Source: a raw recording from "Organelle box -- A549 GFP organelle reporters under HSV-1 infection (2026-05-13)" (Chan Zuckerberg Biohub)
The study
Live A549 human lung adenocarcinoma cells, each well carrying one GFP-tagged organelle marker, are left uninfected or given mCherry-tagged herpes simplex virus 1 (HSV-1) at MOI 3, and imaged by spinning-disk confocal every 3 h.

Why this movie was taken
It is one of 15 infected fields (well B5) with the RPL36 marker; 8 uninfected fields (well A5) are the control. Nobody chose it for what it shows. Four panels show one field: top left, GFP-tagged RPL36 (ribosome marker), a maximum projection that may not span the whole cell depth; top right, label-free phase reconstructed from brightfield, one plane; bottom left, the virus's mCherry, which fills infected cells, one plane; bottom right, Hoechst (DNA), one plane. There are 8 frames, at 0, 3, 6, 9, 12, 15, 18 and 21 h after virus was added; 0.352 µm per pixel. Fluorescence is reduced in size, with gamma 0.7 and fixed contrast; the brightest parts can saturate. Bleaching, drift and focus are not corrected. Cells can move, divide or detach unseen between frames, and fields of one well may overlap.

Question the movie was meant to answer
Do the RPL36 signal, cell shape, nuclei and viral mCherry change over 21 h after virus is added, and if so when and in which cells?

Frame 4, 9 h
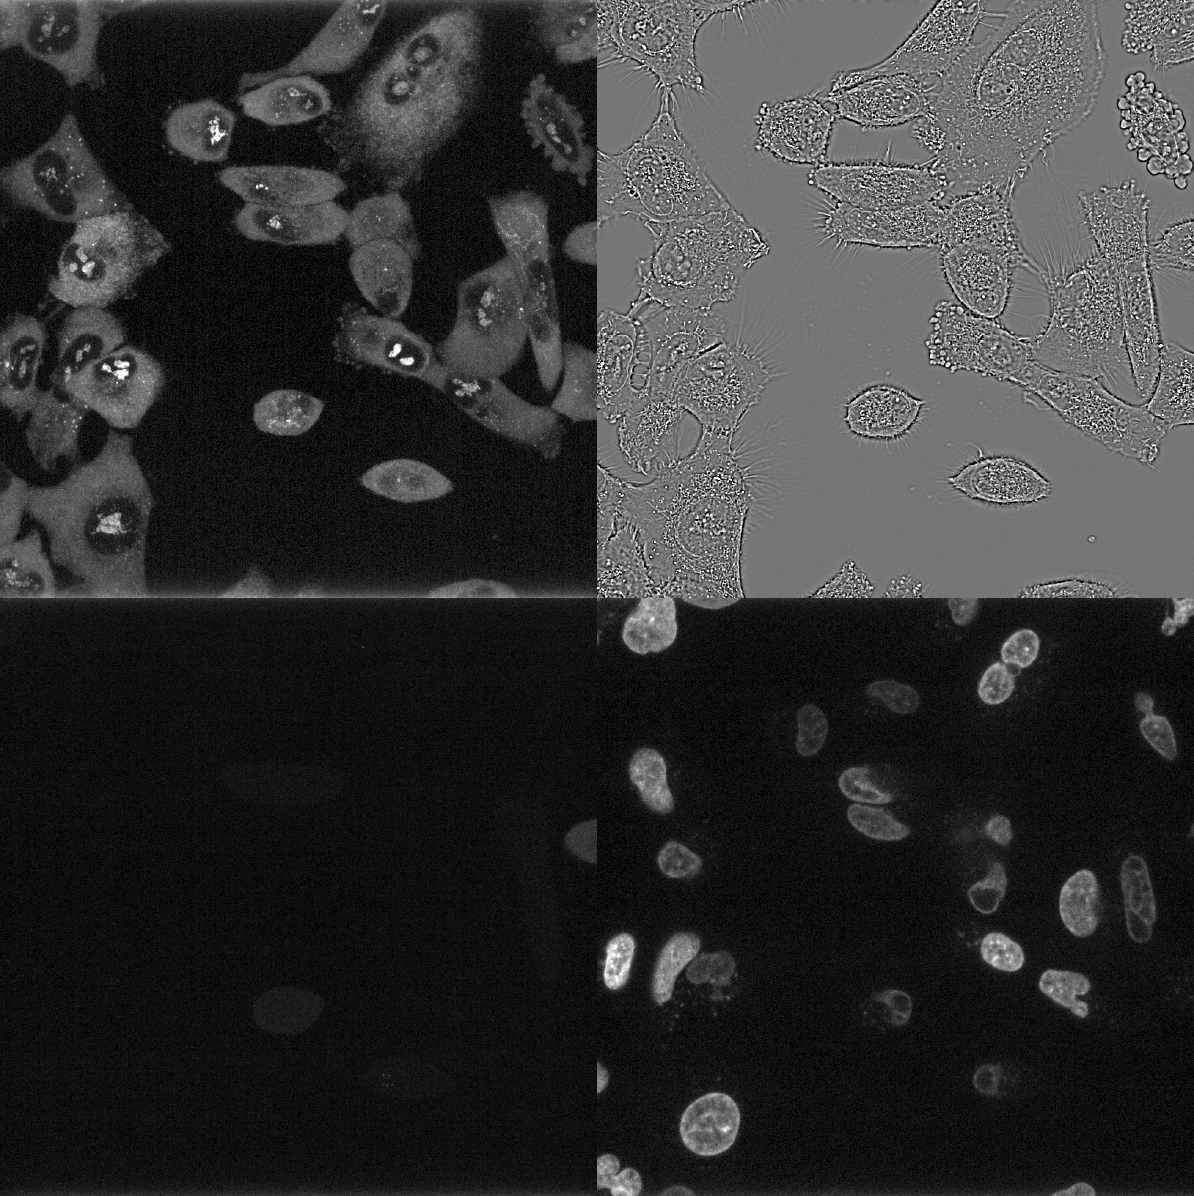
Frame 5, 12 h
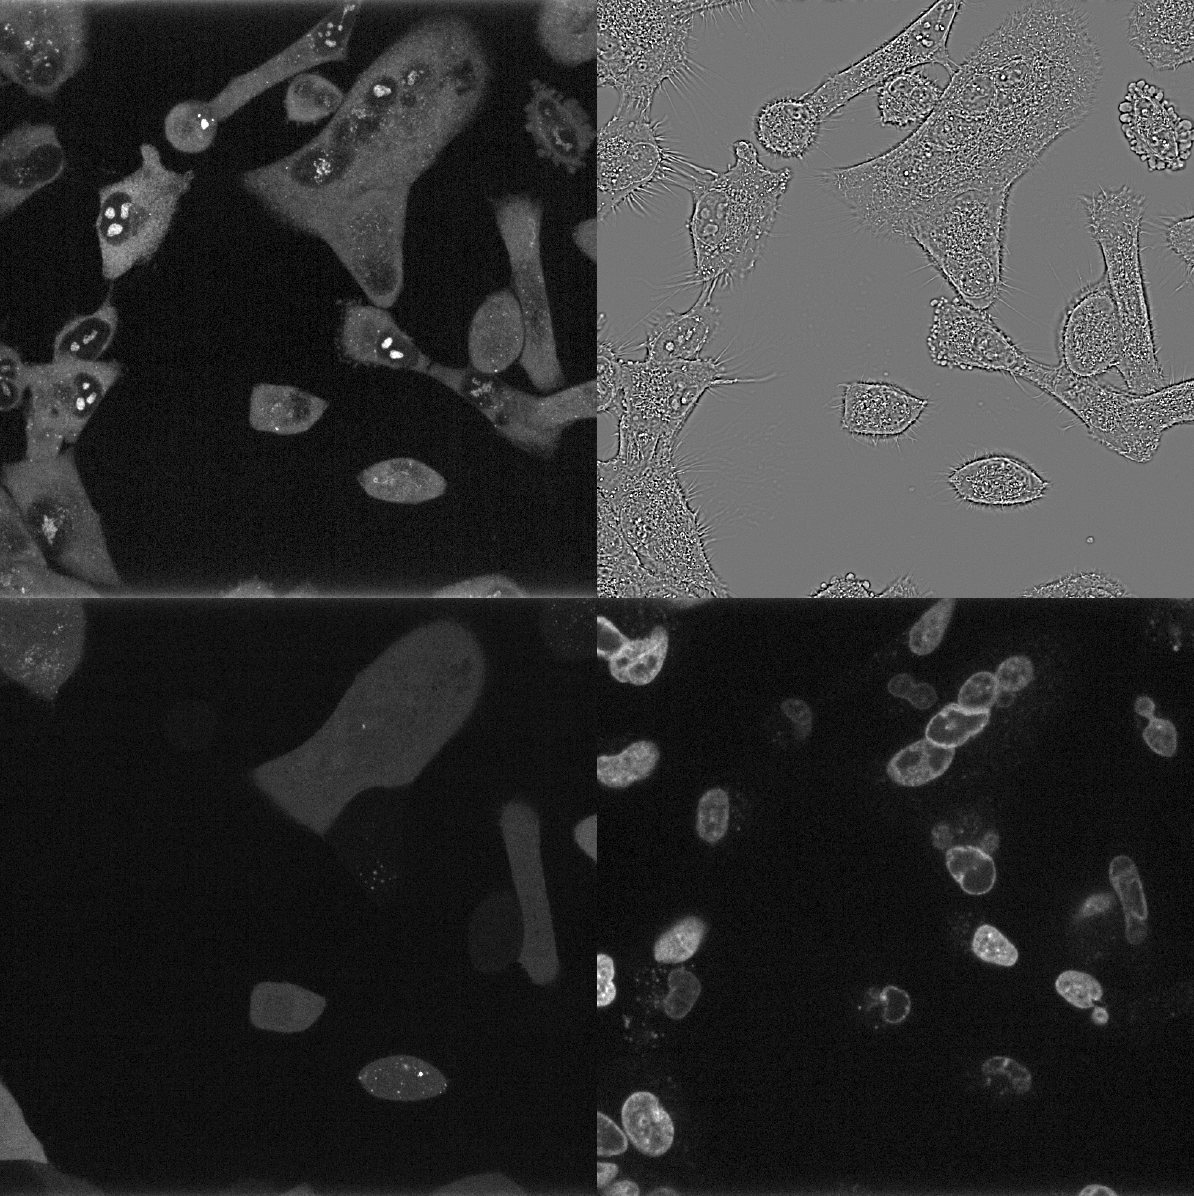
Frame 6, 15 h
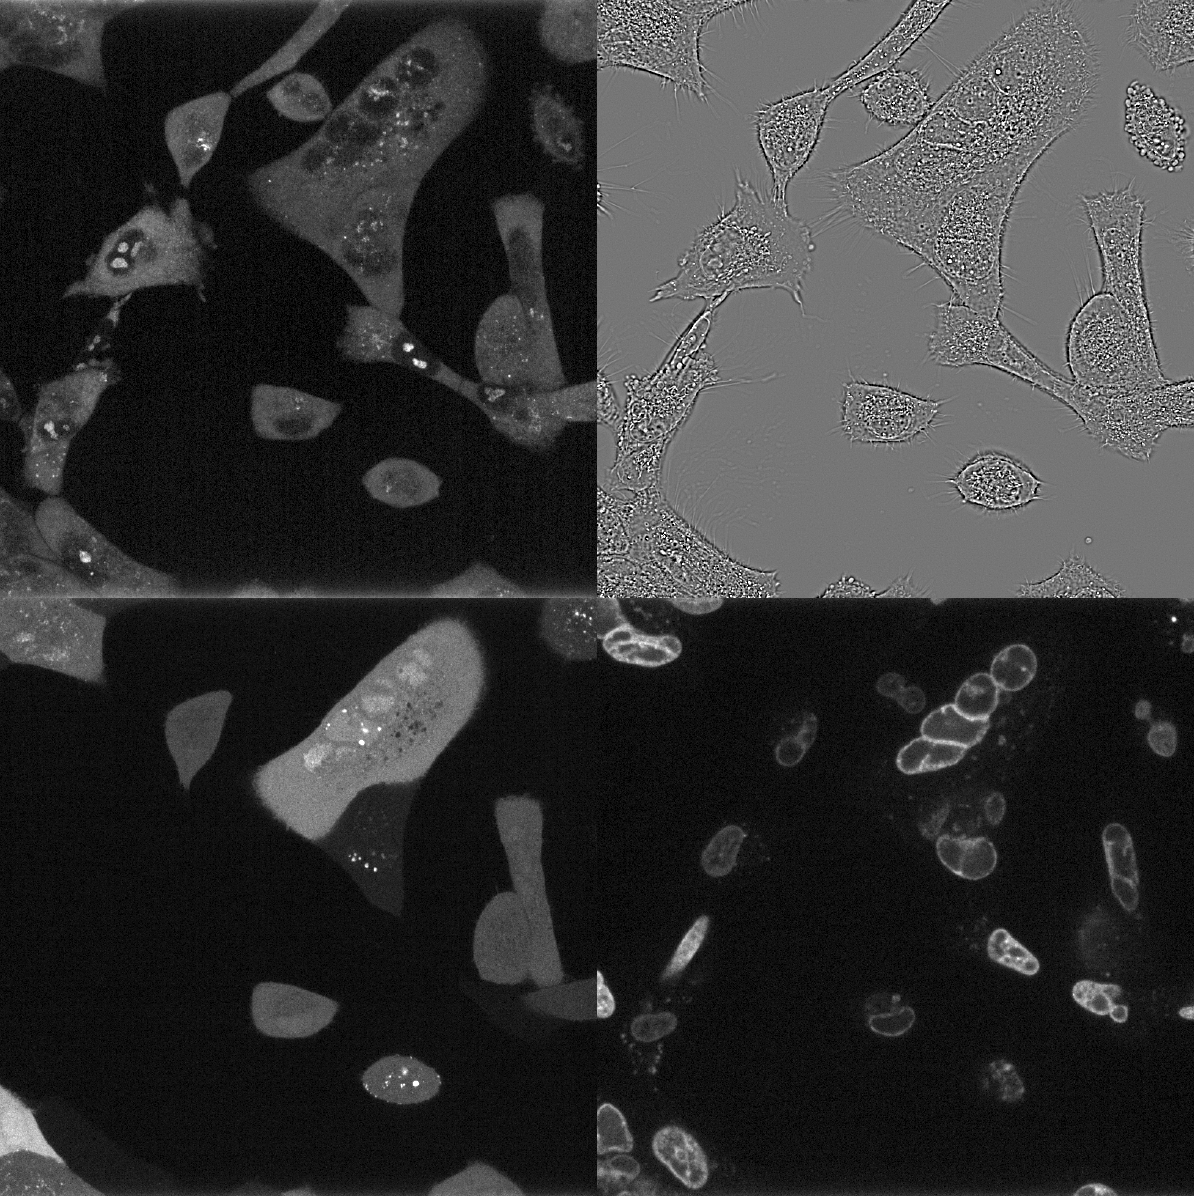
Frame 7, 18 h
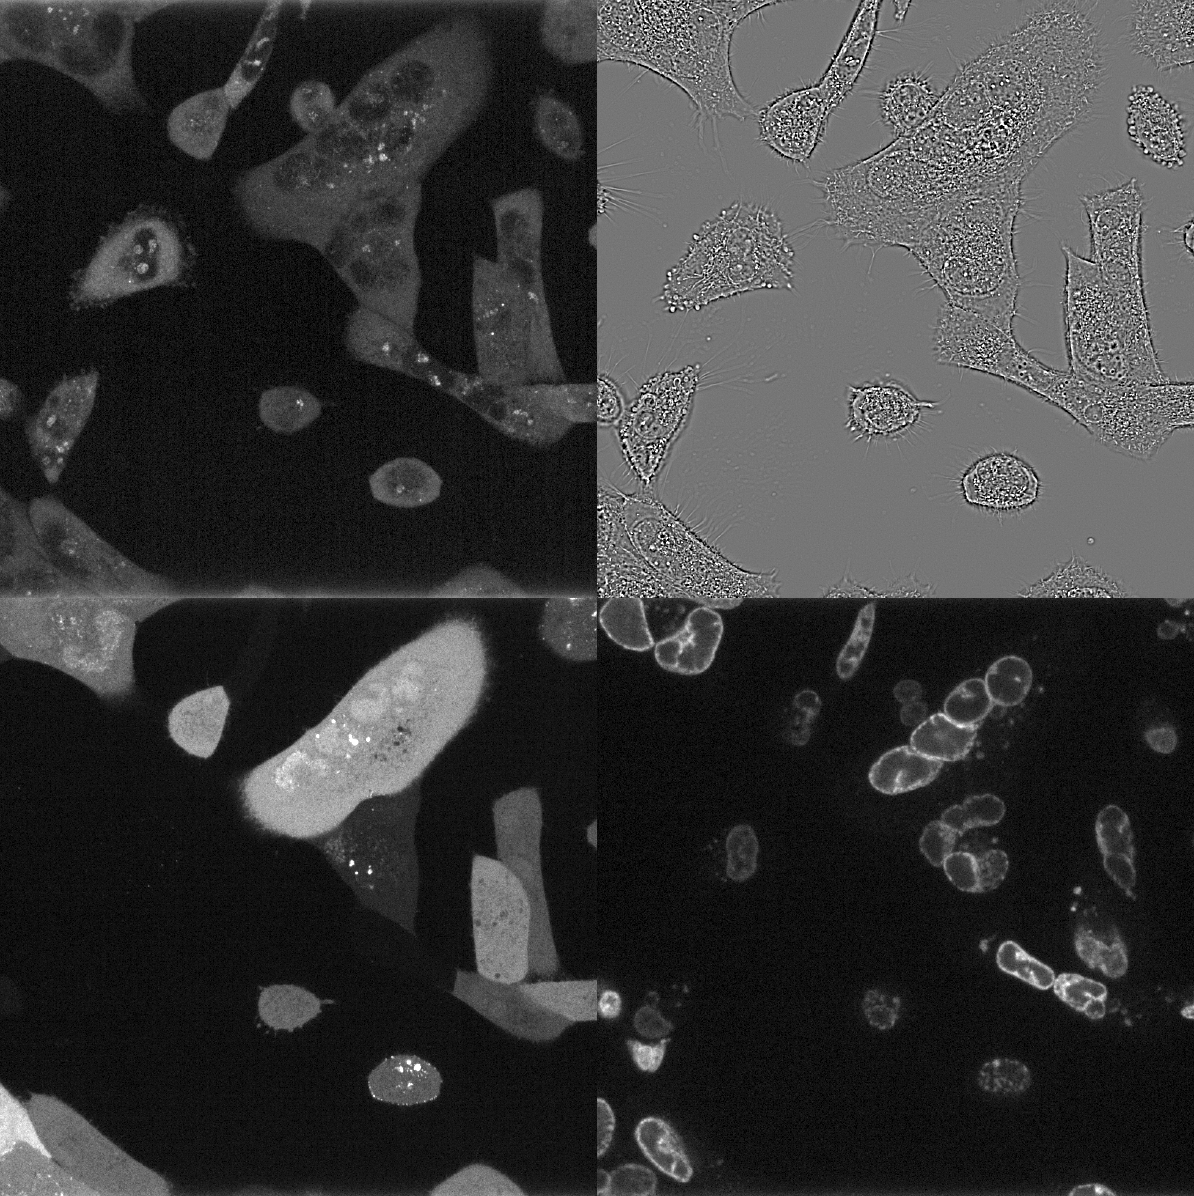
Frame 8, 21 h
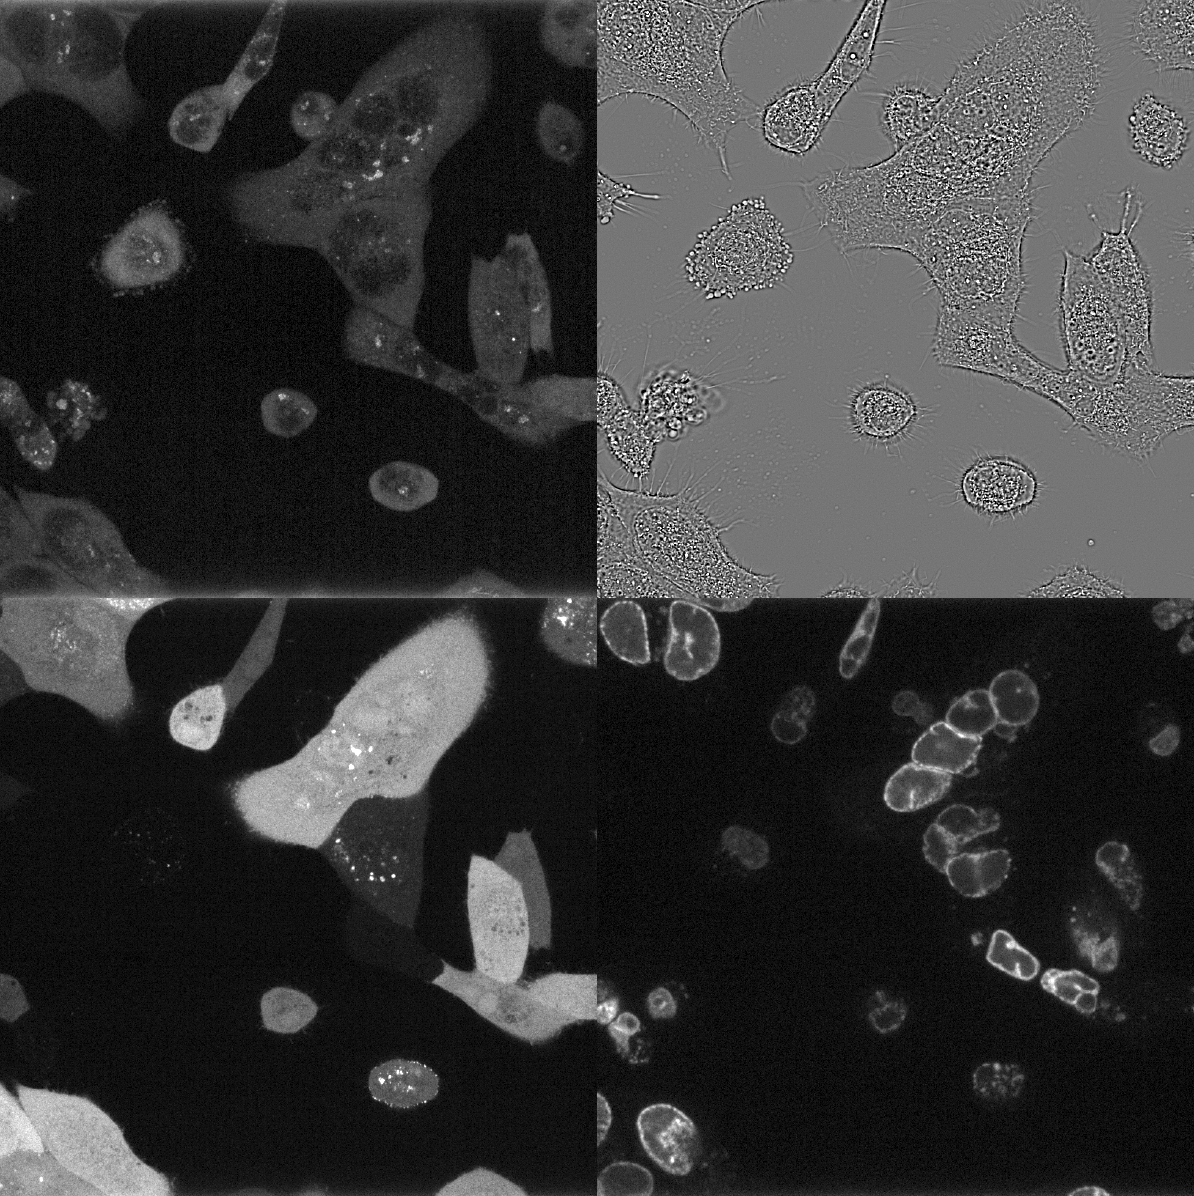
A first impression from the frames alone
Advanced nuclear remodelling with persistently low viral reporter. In the frames, the body below the syncytium has a hollowed, rim-stained main nucleus by 12 h. Its nuclear profiles look nearly as remodelled as the syncytium's at 18-21 h, yet its diffuse mCherry stays far lower for 9 h. The left cell of the central pair has DNA-poor holes from 15 h and has lost its nucleoli by 18 h, but is only just above background at 21 h. Reporter maturation takes much less than 9 h, so delay alone is a poor explanation for the body below. Inference: these cells may carry virus that replicates but has lost or silenced mCherry, may restrict translation late (for example through PKR), or may have stalled before late expression. If so, mCherry-negative does not mean uninfected in this dataset.

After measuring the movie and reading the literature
Remodelled infected nuclei with little viral reporter
In herpes-infected lung cells, two cell bodies in one field showed the hollowed nuclei typical of infection while making about an eighth or less of a neighbour's red viral reporter, so at least these two dim cells would be missed by a strict red threshold.

Limits first. Nothing here stains viral DNA or late protein, mCherry is one focal plane, and the virus construct is not described. Hollow chromatin is therefore an inferred sign of viral replication, based on published live imaging in which chromatin moves to the rim as replication compartments grow.

What is seen: two bodies in this field have hollow nuclei and little mCherry. The lower body has a hollow nucleus at 9 h with no mCherry (identity by eye). It then reads about 7, 41, 57 and 59 at 12-21 h, against 79, 328, 479 and 499 in the syncytium above. The left cell of the pair hollows by 15-18 h but reaches only 15 at 21 h; its partner reaches 374. It is nevertheless above its surroundings (33.4 versus 18.0).

Could the imaging make this? Saturation was absent in samples. Spill-over is confined to about 20 px. Single-plane sampling could dim a thin cell, but the gap persists inside sharply focused nuclei; only stacks would settle it. The GFP panel is a projection, but the finding does not depend on it. Display gamma was inverted.

The two differ. The lower body keeps 9-12.5% of the syncytium's signal and levels off with it, so its output is low rather than late. The left cell is still rising and may be late; one B5_14 cell hollowed while dim and brightened within 3 h.

How unusual are they? Six hours after tracked hollowing, 2 of 27 nuclei (one rounded cell discarded) were below 80, both index cells; at a stricter cutoff, 1 of 22. But B5_14 holds a milder counterpart, hollow from 12 h and level at 90, and 10 of 14 dim tracked nuclei had levelled off by 21 h. This favours the dim end of a broad spread, about 60%.

Evidence against that reading: hollowing came before mCherry in only 7 of 40 tracked nuclei, together in 19, after it in 10, and 4 never turned red. I had expected a general lag; there is none. The left cell is separated from the next lowest hollow nucleus at 21 h (15 versus 68). Rim score and mCherry correlate weakly late (rho 0.26-0.30), and control A5_7 has 11 scores of 1.5 or more.

Reporter loss, silencing and PKR are untested. Wide variation in HSV-1 expression between single cells is known. What is left is a small, single-well case showing that low mCherry need not mean an unremodelled nucleus.

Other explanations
1. Virus genomes that lost or silenced mCherry, alone or mixed with intact ones. For: constant ~12% fits reporter dilution; left cell near zero. Against: both cells have some mCherry; a plaque stain for reporter-negative virus is needed and cannot be run here. About 15%.
2. Late translational restriction (PKR) or stalling before late expression. For: plateau at 18-21 h. Against: syncytium plateaus too; lower body was dim from the start; its RPL36-GFP is not unusually low, but stable GFP cannot report new translation. Needs protein stains; not run. About 10%.
3. Delay only. Lower body under 5% (levels off). Left cell about 50% (still rising; ends at 21 h).
4. mCherry passed from the syncytium or taken up. For: contact and puncta. Against: sharp step at the border, increments fall (34, 16, 2) as donor signal rises. About 5%.
5. Focal plane or thin cell. mCherry and Hoechst are each one slice; a thin cell would look dimmer. Against: nuclear mCherry, where Hoechst is sharp, shows the same gap (68-74 versus about 516; 15 versus 374). Not excluded without stacks. About 5%.
6. Non-viral chromatin change. For: control nuclei sometimes score high (11 in A5_7 at >=1.5). Against: large progressive holes and loss of nucleolar RPL36, as in neighbours. About 5%.

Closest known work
Nearest: PMC6570482 (passages opened). HSV-1 viral expression varies from 1% to over 30% of transcripts even among highly infected cells, with varied timing. Same: wide single-cell spread. Differs: fibroblasts, 5 h, ICP4 reporter and scRNA-seq, no chromatin score. Left as new: two (plus one milder) A549 cells in which hollow chromatin and low reporter are followed together to 21 h.
PMC10374626 (opened): heterogeneous viral proteins in fixed HeLa cells to 12 h; no viral fluorescent reporter comparison in passages read.
PMC7948757 (opened): at MOI 3 infection stages coexist; stages defined by the reporters themselves.
PMC6832731 (opened): chromatin moves to the rim as replication compartments enlarge (about 4 h Vero, after 7.5 h B cells); imaged with ICP4-tagged virus.
PMC10901367 (opened): many early-reporter-positive neurons never show late mCherry-VP26; no nuclear readout.
PMC5138200 (opened): few incoming genomes start expression; a possible cause, untested here.
PMC5977213 (opened): in competition with parental virus, progeny became 70% non-fluorescent; plausibility only for rival 1.

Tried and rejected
My first claim that mCherry lags hollowing by about 3 h in general: withdrawn (hollow first in only 7 of 40). Rounded cell at 314,101 as a third case: dropped, chromatin not visibly hollow. Spill-over beyond 20 px and steady leakage: rejected. Saturation: none sampled. Delay for the lower body: rejected by plateau. Hand-placed syncytium samples missed the body in some frames and were replaced by masks. Automatic tracks include link errors (one falls 50 to 5) and missed the B5_14 counterpart, which was found by eye.

